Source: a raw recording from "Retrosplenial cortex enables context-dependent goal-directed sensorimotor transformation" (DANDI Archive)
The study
Thirsty head-fixed mice can earn water by licking within 1 s of a single-whisker deflection, but only while one of two background noises plays; licking after a tone is always rewarded. The authors ask how context changes cortical activity from sensation to movement.

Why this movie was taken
It is one of many sessions combining imaging with brief laser silencing of one site per trial. The line is inferred to be VGAT-ChR2 (blue light excites inhibitory neurons). Awake mouse PB189, left dorsal cortex through the skull, widefield; single cells are not resolved. jRGECO1a: brighter means more population calcium, but blood volume also alters brightness (uncorrected). Any bright spot under the laser is a light artefact. One dF/F panel, minus each pixel's 25th percentile, -3.0% (black) to +8.7% (white). Anterior right, lateral up, midline along the bottom; top right corner outside the brain. Pixels 27.8 µm; 0.1 s per frame (5 raw frames averaged). Four 5 s trials in pink noise (whisker rewarded) are joined, so the picture jumps at 5, 10 and 15 s. Stimuli: none at 1 s, whisker at 6 s, none at 11 s, tone at 16 s. The laser is on for 1 s from each time: off the left edge (control), x 49% y 46%, control, x 27% y 46% (from left, top).

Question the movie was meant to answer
How does cortical fluorescence change, where and when, around each stimulus and laser period?

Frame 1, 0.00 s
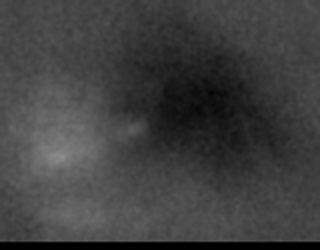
The left dorsal cortex of an awake, thirsty mouse is resting between events, with no stimulus due and the laser still off. Each patch pools jRGECO1a calcium signal from many neurons and their processes. In mice generally, a whisker deflection travels through brainstem and thalamus to barrel cortex, then within tens of milliseconds reaches secondary somatosensory and whisker motor cortex; frontal and tongue-jaw motor areas become involved when the animal licks. In pink noise, whisker deflection predicts water, so this sensation should be turned into licking. The experiment tests which steps are needed by using light to drive inhibitory neurons, presumably through ChR2, which would silence nearby excitatory cells.

Activity is already uneven. Posterior cortex, probably visual and adjoining parietal or retrosplenial areas, sits modestly above its baseline, perhaps 2-3%, whereas a broad central-to-anterior territory, probably sensorimotor cortex, lies below baseline. That pattern would fit a mouse sitting quietly without licking or whisking, but behaviour is not visible and lingering blood-volume changes could also darken this region. A small brighter focus at the posterior edge of the dark territory cannot be a laser artefact now; it may be local activity or a vascular effect.

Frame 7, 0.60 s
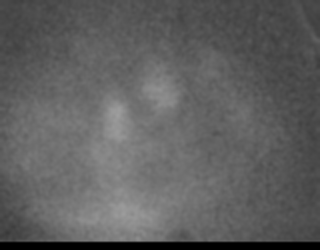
The cortex is generating large, synchronised activity of its own, with no scheduled stimulus and the laser still off. The central-to-anterior, probably sensorimotor, population falls silent together, partly recovers, then drops to its lowest level at 0.3 s, when the posterior patch has also lost its raised signal. Within 0.1 s a compact, probably somatosensory, population fires and its jRGECO1a signal rises to roughly 3% above baseline. It fades at 0.5 s, then by 0.6 s most of the hemisphere is active, strongest there, in a second focus just posterior, and in a posterior band along the midline, probably retrosplenial cortex.

Swings of several percent within 0.1 s are too fast for blood volume, so my earlier vascular explanation for the dark territory is less likely. In quietly awake mice, cortical neurons often fluctuate together at a few hertz, which probably explains this. The final broad rise could also accompany unseen whisking or another movement. Any response will therefore start from a moving baseline.

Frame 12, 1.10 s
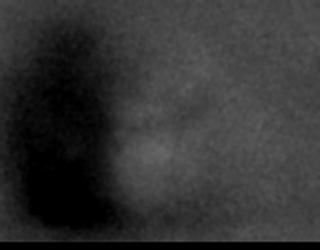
Before the laser, activity in this hemisphere moves medially. The first compact focus fades by 0.7 s, while activity in the posterior one extends toward the midline and forward, peaking near 4-5% around 0.8-0.9 s over probable limb-trunk somatosensory and adjoining motor cortex. That pattern suggests a body movement, and a brief shift-like brightening of the edge outside the brain fits one.

Most of the hemisphere then quiets. As the off-cortex control light starts, posterior cortex dims at 1.0 s and is at or below -3% by 1.1 s, deepest near the midline, in probable visual and retrosplenial areas. The central patch is still about 1-2% above baseline. Blood volume should not act this quickly. Stray light driving posterior inhibitory neurons is one explanation; a spontaneous synchronous silence is another, especially as activity was already waning. If the light is responsible, this control is not neutral for posterior cortex.

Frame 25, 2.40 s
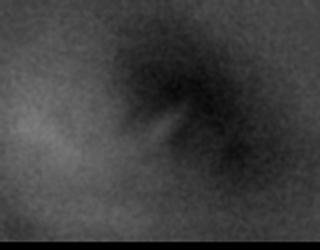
Posterior cortex is pushed down for most of the control-light second but keeps trying to escape. Probable visual cortex alternates, nearly regaining baseline at 1.2 s and partly at 1.7 s, before staying at -3% from 1.8 to 2.0 s. The posterolateral territory around the mapped auditory area holds more steadily, at about -2 to -3% throughout. Most of this cortex is back near baseline by 2.2 s, and visual cortex is roughly 2% above it by 2.4 s, perhaps as a rebound. Steady posterolateral suppression that ends with the light strengthens the stray-light explanation: inhibitory neurons driven from beyond the edge could silence excitatory cells, while ongoing drive intermittently breaks through. One trial cannot exclude a spontaneous silence.

Meanwhile, without a stimulus, a lateral somatosensory patch just anterior to mapped whisker cortex activates at 1.3 s with a smaller anteromedial, probably motor, patch. Most of the hemisphere dims at 1.5-1.6 s; the lateral patch then fires at 1.8 s, falls silent at 1.9 s and fires again at 2.0 s. This flicker is as fast as 0.1 s frames can follow and fits the few-hertz fluctuations of quiet cortex. By 2.4 s sensorimotor cortex has quieted to about -2%, restoring the opening pattern.

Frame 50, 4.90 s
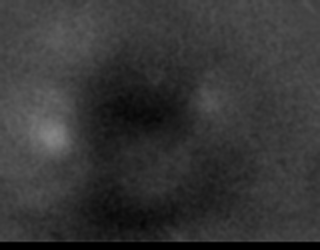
With the laser off and no stimulus due, sensorimotor cortex bursts harder than at any time so far. Probable visual cortex is the active area at first, peaking near 4% at 2.8 s; a peak 0.8 s after light-off is late for rebound. Central sensorimotor cortex is at the -3% floor at 2.7 s, then swings up by more than 6% within 0.2 s. The oblique anterolateral band, which overlies the mapped tongue-jaw sensory and motor areas, is active from 2.9 to 3.1 s, drops back at 3.2 s, then fires to nearly 7% at 3.4-3.5 s while medial cortex stays at or below baseline.

The burst then passes posteriorly. By 3.7 s the band has quieted and a compact lateral somatosensory population, at and just anterior to mapped whisker cortex, reaches nearly 7%, halves at 3.8 s and fires again to 6% at 3.9 s. Unseen jaw, face or whisker movement could drive this sequence, although no lick response was recorded in this trial; the on-off flicker also fits a spontaneous rhythm.

Activity is weaker afterwards, with a medial patch near 2% at 4.1 s and the band near 3% at 4.6-4.7 s. By 4.9 s central cortex and a midline strip fall to about -2% without light, so brief silences are not proof of a laser effect. A posterior focus is near 3% at that moment, so this is not a repeat of the posterior suppression.

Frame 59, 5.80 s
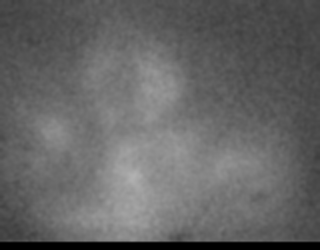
A new trial begins at 5.0 s, so the near-even activity there is not recovery from the silence at 4.9 s. With no laser and the whisker stimulus still ahead, neighbouring populations take turns. By 5.2 s a compact population at the mapped whisker somatosensory cortex fires to about 4% with no deflection, while cortex anterolateral to it falls toward -2%. That patch has mostly faded at 5.4 s, and by 5.5 s much of the silent territory rises to nearly 2% as an oblique band, possibly orofacial sensorimotor cortex. A pocket behind the band stays quiet until 5.6 s, then fires to more than 4% at 5.7 s together with a frontal, probably motor, focus.

Within another 0.1 s activity becomes broad, reaching 4-5% in medial, probable limb-trunk and retrosplenial areas and extending into motor cortex; the anterolateral band stays near 2%, so it no longer stands out. Movement or a rise in arousal could recruit these areas together. The same posterior focus recurs in this separate trial, suggesting a fixed, probably visual site. Whisker-evoked activity must now be separated from a cortex already raised before the stimulus, and from spontaneous firing of whisker cortex itself.

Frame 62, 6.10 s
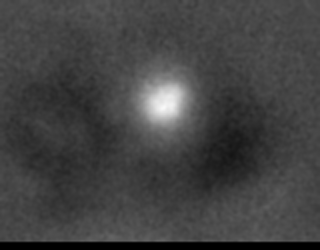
The light now drives inhibitory neurons in central, probably somatosensory, cortex just as the whisker stimulus is due, and most of the hemisphere loses its activity. The collapse partly precedes the light: by 5.9 s the central patch has already gone quiet, while the medial cortex and posterior focus are still at 3-4%. At 6.0 s a spot appears at the laser site and nearly everything else drops to near or slightly below baseline.

By 6.1 s the spot is intense. It is light artefact, so silencing at the target itself cannot be read. Mapped whisker cortex, however, lies more than 1 mm behind the target, where little of the glow reaches, and it keeps falling, from about 2% at 5.9 s to near zero at 6.1 s. In an unlit trial from another session of this mouse, the same area jumped by about 3% within 0.15 s of a deflection. The usual sensory response is therefore missing or hidden under the downswing here. In other VGAT-ChR2 mice photoinhibition spreads beyond 1 mm, because nearby cortex loses excitatory input (PMC6892606).

Cortex anteromedial to the spot, probably motor, sinks to about -2%, and posterior cortex to about -1%, less than under the first control. The spontaneous downswing could explain part of this.

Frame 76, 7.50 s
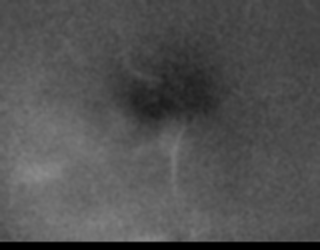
The inhibitory network now holds sensorimotor cortex down for most of the light period, and the suppression lifts once the laser stops. Activity around the artefact falls into a dark collar, deepest at about -3% in anteromedial, probably motor, cortex. It persists from 6.3 to 6.8 s, weakens by 7.0 s and is almost gone at 7.1-7.3 s. This timing makes a purely spontaneous downswing less likely; direct light spread and lost excitatory input both remain possible.

Far posterior, probably visual, cortex escapes, at about 1-2% above baseline while the light is on, whereas visual-parietal cortex nearer the collar is intermittently pulled in. Suppression therefore depends on where the light lands. Mapped whisker cortex never shows a response, sinking to about -1% by 6.7 s, and no frontal activation follows. No lick response was recorded, so this was a miss; the missing sensory signal could be its cause, but one trial cannot show that.

By 7.5 s the former laser site sinks again to about -1.5%. A second neural silence or a vascular response could explain this. A thin vessel-like line brightens medially during the light, clearest from 6.8 s, suggesting altered blood content or oxygenation, or slight tissue movement; blue light alone dilates cortical arterioles in mice without opsins (PMC5290324).

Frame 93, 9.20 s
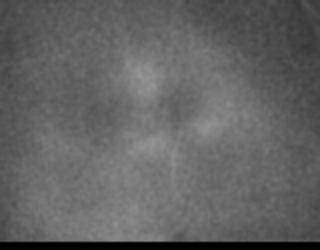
The former laser site stays quiet for more than a second after the light ends, then rejoins ongoing activity quickly. It fluctuates between about -1.3 and -2.4% until 8.4 s, deepest at 7.9-8.2 s, but by 8.6 s it is slightly above baseline. A jump that fast points to neurons resuming firing, so delayed vasodilation cannot be the whole cause of the low signal. The medial vessel-like line persists steadily through 9.0 s and is fading at 9.2 s, a slower course that does fit a vascular component.

Meanwhile, the oblique anterolateral band, possibly orofacial sensorimotor cortex, activates to about 3% at 8.1 s and again, more broadly, from 8.7 to 8.9 s, when it reaches almost 5%. Whisking or jaw movement could drive it; no lick response was recorded in this trial, though a late lick would not be listed. The same band beside a quiet pocket appeared before this laser pulse, at 5.5 s, so the contrast need not be a laser after-effect.

By 9.2 s three probable somatosensory and motor patches surround a weaker core just anterior to the laser site; incomplete recovery or ordinary patchiness could explain it.

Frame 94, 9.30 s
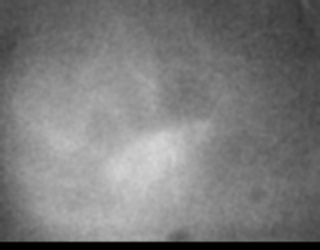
Posterior and medial cortex now fire together in the broadest spontaneous event so far, with no stimulus or laser. Within 0.1 s, a probable limb-trunk somatosensory population, just posteromedial to the former laser site, climbs from about 2-3% to more than 6%, with a tongue reaching anteriorly, probably into motor cortex. Probable visual, parietal and retrosplenial areas rise with it to about 4-5%, including a posterolateral focus, whereas lateral frontal cortex hardly changes.

The rise is too fast for blood flow. It resembles the medial activations at 0.8 and 5.8 s, so a recurring brain state or body movement, perhaps with arousal, is a likely cause; behaviour is unseen. More than 2 s after light-off, a simple rebound is unlikely.

The former laser site itself reaches about 3%, so its neurons can again join network activity. A pocket anterolateral to it stays low, beside a sharp border that probably follows an area boundary, which favours ordinary patchiness over incomplete recovery.

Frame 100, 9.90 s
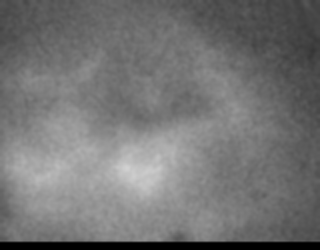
The large posterior-medial event peaks and breaks up here, still with no stimulus or laser. By 9.4 s the probable visual and parietal populations jump from about 4-5% to 7%, then begin to fade. The probable limb-trunk patch lasts longer, peaking at 9.6 s at the display's ceiling of 8.7%, then loses at least 2% within 0.1 s. Such an abrupt drop suggests that many neurons stopped firing together. The staggered peaks suggest a brief shared drive, perhaps arousal, outlasted by movement-related sensory input to the limb-trunk area; behaviour remains unseen.

Frontal cortex stays far less active, so this is not a hemisphere-wide burst. From 9.8 s the oblique anterolateral band, possibly orofacial sensorimotor cortex, rises to about 3%, while the pocket behind it falls to about 2%. That contrast recurs as in earlier intervals, supporting fixed area boundaries. The former laser site joins the event, then dims with the pocket, so it follows the local network rather than remaining silenced.

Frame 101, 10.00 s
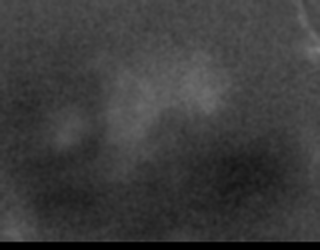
A third trial starts here, so the posterior-medial event did not collapse in 0.1 s; how it ended was not recorded. In this new trial, with no stimulus and the laser off, the cortex is in a quieter, differently arranged state. Two lateral populations, probably somatosensory and possibly including whisker or orofacial areas, sit about 1-2% above baseline, and a weaker posterior focus is near 1%. Medial cortex is low, with probable frontal motor areas at about -2% and retrosplenial-visual areas near -1.5%.

The quiet motor territory overlaps part of the region that dimmed beside the laser spot in the previous trial. It falls less far here, -2% rather than -3%, but does so without light, so a low frame alone cannot show silencing there; persistence through the light period remains the stronger evidence. Lateral activity beside medial quiet could reflect slight whisking or ordinary fluctuation, but one frame cannot separate them. The brighter edge outside the brain may mark a small tissue shift.

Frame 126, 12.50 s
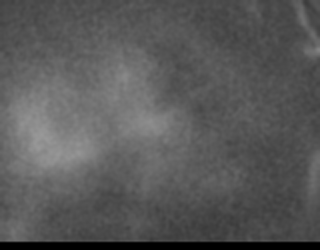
The second control-light period again pulls posterior cortex down, and the repeat makes chance a poorer explanation. Before it, a medial retrosplenial and limb-trunk activation at 10.1-10.2 s spreads into a broad one by 10.4 s, which contracts to separate foci by 10.8 s. Under the light, the posterolateral territory around mapped auditory cortex is low from 11.1 s until light-off, at about -1 to -1.5%. Probable visual cortex resists: a focus there fires to about 4% at 11.1 s, and the area alternates between about -1.6% and baseline until 11.6 s. Only from 11.7 to 12.0 s does it stay low, reaching -3%, while frontal cortex stays slightly above baseline.

No unlit second in either territory averages below baseline, whereas both control-light seconds do. Stray light recruiting inhibitory neurons remains the likeliest cause, with lost local excitation perhaps helping the silence spread. A tdTomato mouse given the same control light shows no posterior fall, which argues against a purely optical or vascular effect.

At 12.1 s, just after light-off, only a posterior remnant stays low; by 12.5 s a visual-parietal crescent reaches 3-4%. Rebound is common after 1 s of photoinhibition in other mice (PMC6892606), but this climb takes half a second, so spontaneous activity remains possible.

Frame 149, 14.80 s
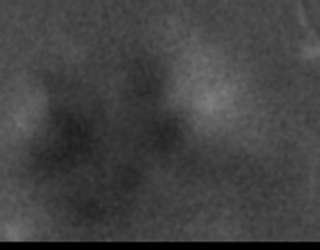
The probable visual population stays active long after the control light ends, then falls silent with no light. It sits near 2-4% from 12.5 to 14.5 s, filling its earlier crescent into a compact, sharp-edged patch by 13.3 s that probably follows area borders. A brief rebound could start this, but 2 s of activity needs another drive, perhaps arousal or visual input. After the first control, this activity broke up sooner, so its duration is not a fixed light response.

Sensorimotor areas change partners meanwhile. Lateral somatosensory populations, just anterior and lateral to mapped whisker cortex, fire to about 5% at 12.8 s and again at 13.1-13.2 s. At 13.3 s a lateral focus and the oblique anterolateral band remain active while medial cortex is quiet; by 13.5 s medial, retrosplenial and whisker areas have all joined the posterior activity at about 3%. A lateral pocket sinks to about -1% by 14.4 s.

Posterior activity collapses at 14.6 s, and by 14.8 s most posterior and central cortex is low, to about -1.5%, while the band holds near 2%. This unlit silence is shallower than the -3% under control light, modestly supporting a light effect there.

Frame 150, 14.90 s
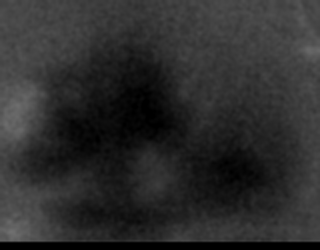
Sensorimotor cortex now joins the unlit silence, which deepens to the display floor within 0.1 s. The oblique anterolateral band stops holding out, losing roughly 2% to end just below baseline. The lateral and central, probably somatosensory, populations sink to about -3%, as does an anteromedial, probably motor, area that was only slightly low. So fast a fall across separate areas suggests that many neurons stopped firing together, probably a shared network down-phase as seen in quiet wakefulness; blood volume is too slow.

The silence is not uniform. A medial, probably limb-trunk, patch stays near -1%, and a posterior focus, perhaps lateral visual cortex, is still 1-2% above baseline, so some local drive persists.

Unlit cortex can therefore reach -3%, so depth alone does not prove a light effect. The areas differ, however: here the floor is reached in sensorimotor and midline cortex, whereas the visual territory suppressed by control light falls only to about -1.7% and the posterolateral one barely dips. Location and a full second of low signal remain the better evidence for light.

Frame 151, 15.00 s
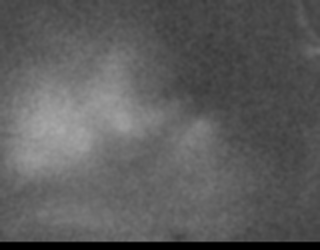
A fourth trial begins here, so this is not a rebound from the silence at 14.9 s, whose ending was not recorded. In the new trial, with no stimulus and the laser off, posterior cortex is already active: a broad, probably visual and parietal, population sits near 4% above baseline. A neighbouring, probably somatosensory, patch reaches a similar level and sends a weaker arm laterally. A smaller focus further forward, possibly at the somatosensory-motor border, is near 2-3%.

Frontal and anterolateral cortex stays near baseline, including the oblique band that is often active, and medial cortex is only about 1-1.5% up. Arousal or visual input could favour posterior areas this way, but one frame cannot distinguish them from ordinary fluctuation.

The site to be illuminated at 16 s lies within this active territory. A fall there would need to be timed to the light and last through it, because spontaneous activity alone can collapse within 0.1 s.

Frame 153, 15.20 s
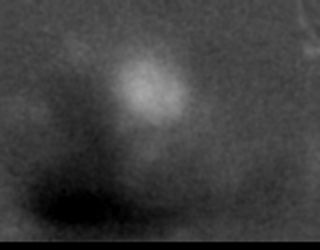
Activity hands over from posterior to somatosensory cortex within 0.2 s, still without stimulus or laser. The probable visual-parietal population loses its raised signal in two steps, from about 4% to 2-3% at 15.1 s and then to baseline or slightly below. Posteromedial cortex, probably retrosplenial and adjoining visual areas, keeps falling and reaches the -3% display floor. Meanwhile a lateral, probably somatosensory and possibly whisker, territory first dips to about -1.5%, together with a frontal, probably motor, pocket; by 15.2 s most of that lateral territory has fired to about 4%, while the frontal pocket is back near baseline.

A jump from silence to strong activity in 0.1 s suggests a local down-to-up switch, as in the few-hertz fluctuations of quiet mice. A whisker movement could supply the drive, but behaviour is unseen. Posterior silence beside somatosensory firing shows that these areas are not sharing one rhythm here.

The site to be lit at 16 s has already dropped to about -1%, so its decline from 15.0 s cannot count as silencing.

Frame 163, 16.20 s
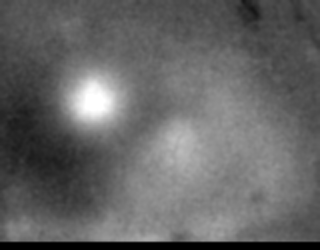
The tone comes at 16.0 s with light on posterior somatosensory-parietal cortex, and within 0.2 s frontal and central populations fire together: probable motor cortex, including the anterolateral band, goes from near baseline to about 3%, having started to rise at 16.1 s. A focus reaching 4-5%, possibly limb sensorimotor cortex, was also active without a stimulus at 15.7 s. No lick response was recorded, so this breadth is not a cue turned into rewarded licking. Abrupt dark distortion at the edge outside the brain suggests tissue motion, perhaps a body jerk or face movement; in other mice, tones trigger brief whisking and whole-body twitches without any task (PMC13326863). Arousal, or a lick plan that was not executed, could contribute. It is the clearest stimulus-timed rise so far, though still one trial.

The spot at the laser site, faint at 16.0 s and intense now, is artefact. Cortex posteromedial to it sits near -1.5% and is left out of the rise, but neighbouring posterior cortex had already fallen to about -2% at 15.7 s, so silencing is unproven. Before the tone, somatosensory foci kept alternating, a lateral one reaching 6% at 15.8 s and collapsing between 15.9 and 16.0 s.

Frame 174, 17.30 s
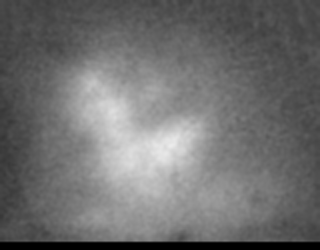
Inhibition appears to hold posterior cortex down through most of the light, while frontal sensorimotor cortex carries on. Posteromedial cortex, probably visual-retrosplenial, stays below baseline and deepens to nearly -3% at 16.7 s, and by 16.9 s shallower low signal encircles the laser artefact. Its medial part is already back above baseline at 16.9-17.0 s, before the laser stops, so only the ring nearer the light follows the whole period. The oblique band, possibly orofacial sensorimotor cortex, rises to about 4-5% at 16.6-16.7 s, then weakens. The distortion outside the brain lasts through 16.6 s and is gone by 16.8 s, so body or face movement may help sustain the band; no lick response was recorded.

Within about 0.1 s of light-off the ring has gone and a probable limb-trunk wedge reaches about 5%. The round signal at the laser site at 17.1 s may include residual light, but by 17.3 s an elongated active patch reaches mapped whisker cortex and joins the wedge, above 6%. Rebound could explain the patch. The wedge, largely outside the silenced area, may instead reflect movement or arousal; with no lick, reward is an unlikely cause. The site lit at 6 s stayed quiet afterward, so rebound is not a fixed outcome.

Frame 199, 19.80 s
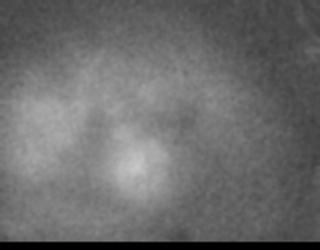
The limb-trunk somatosensory population, and probably adjoining motor cortex, now sustains and then intensifies its own activity, while the patch at the former laser site fades by 17.7 s. That brief patch remains compatible with rebound. The wedge behaves differently: it stays near 5-6% through 18.1 s, climbs from 18.2 s and passes the display ceiling of 8.7% most widely at 18.6-18.7 s, more than 1.5 s after light-off, too late for simple rebound. Much of the hemisphere rises with it, but frontal cortex changes least.

This resembles the unlit event at 9.6 s, so a recurring body movement or arousal state is the likelier drive. Reward consumption is not, because no lick response to the tone was recorded and water requires a lick. Texture and thin lines outside the brain and near the midline from 18.1 to 19.0 s suggest tissue movement, though the midline one may be vascular.

Activity falls to about 6% by 19.0 s, briefly recovers to 7% at 19.2 s, and the wedge loses its anterior arm by 19.4 s. By 19.8 s a compact posterior core remains, and a separate, probably visual population has risen to about 4%, showing that these areas can again be active independently.

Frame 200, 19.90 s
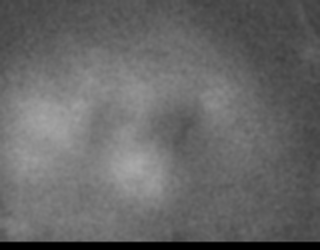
The limb-trunk somatosensory population is winding down about 3 s after light-off, its core falling from nearly 6% to about 4.5% in 0.1 s, probably as the movement or arousal behind it wanes. The probable visual population barely changes, holding near 4%, so the decline is not shared across the hemisphere.

Just anterior to the site lit at 6 s, a sensorimotor pocket loses about another 1% but stays slightly above baseline, while a small focus anterolateral to it, within the oblique band, holds or rises slightly to 3-4%. This contrast also appeared before that light pulse, so it probably reflects local circuit boundaries rather than lasting inhibition.

Across the four trials, low posterior signal during the control light is the best-supported laser effect, and the tone gave the clearest stimulus-timed rise, without a lick. Mapped whisker cortex showed no response to the one deflection, delivered under light and missed by the mouse; single trials cannot separate other changes from this strong ongoing activity.

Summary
The dorsal cortex of this awake mouse never settles into a fixed resting state. Neighbouring populations rise and fall within 0.1-0.2 s, too fast for blood volume to be the main cause. Lateral somatosensory patches flicker on and off between frames, as at 1.8-2.0 and 3.7-3.9 s, and the band over tongue-jaw areas fires to nearly 7% at 3.4-3.5 s without any recorded lick. Probable limb-trunk cortex is a recurrent hub, active at 0.8, 5.8, 9.3-9.9 and 17.1-19.9 s, perhaps with movement or arousal. Visual-parietal cortex sometimes joins it and sometimes acts alone, as at 12.5-14.5 s.

Light, presumably by driving inhibitory neurons, is imposed on this moving background. During both control periods (1-2 and 11-12 s) posterolateral cortex stays low and visual cortex is low on average, with brief escapes. Sensorimotor cortex darkens around the central site (6.3-6.8 s), and posterior cortex around the second site (16.7-16.9 s). Surrounding cortex recovers within about 0.2 s of light-off, but the central site dips again until 8.4 s. After the tone, frontal and central cortex brighten by 16.2 s. No trial contains a lick response, so this is not rewarded licking; tones alone can trigger twitches and whisking in other mice (PMC13326863).

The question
Partly answered. Averaged over each control-light second, visual cortex is at -2.3% and -1.1%, and posterolateral cortex at -2.3% and -1.2%; no unlit second here averages below zero in either. Visual cortex is then 2-4% above baseline by 2.4-2.8 and 12.5 s. With whisker plus central light, activity that was already waning drops at 6.0-6.1 s, a collar at -3% lasts until about 6.8 s, and mapped whisker cortex shows no rise, although it lies outside most of the artefact and rose about 3% after an unlit deflection in another session of this mouse. The mouse missed. With tone plus posterior light, motor and central cortex rise by 3% at 16.2 s while posteromedial cortex falls to nearly -3% at 16.7 s, recovering partly before light-off. Artefact hides both targets, and stimulus and site changed together, so causes cannot be separated from single trials.

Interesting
1. The off-cortex control is probably not neutral. Posterior cortex was low in both control periods and in a third stimulus-free one from another session of this mouse. Posterolateral cortex also lagged the rest of the hemisphere under control light in a second jRGECO1a mouse, but not in a tdTomato mouse. Stray light recruiting inhibitory neurons would explain this; photoinhibition also spreads beyond 1 mm (PMC6892606). Good confidence in the fall, moderate in the cause. Shield the light, and test opsin-negative jRGECO1a mice.

2. Light may have blocked the whisker response from a distance. The central target is more than 1 mm from mapped whisker cortex, yet no response appeared and the mouse missed. Low confidence: one trial, on a falling baseline. Average whisker trials by light site, and compare hits with misses.

3. The limb-trunk hub repeatedly brightens without light or a stimulus, reaching the display ceiling at 9.6 s and passing it at 18.3-18.9 s. It may report limb or postural movement, or arousal. The recurrence is fairly certain, the cause is not. Align it with paw, face and pupil video, then test whether movement onset precedes the rise.

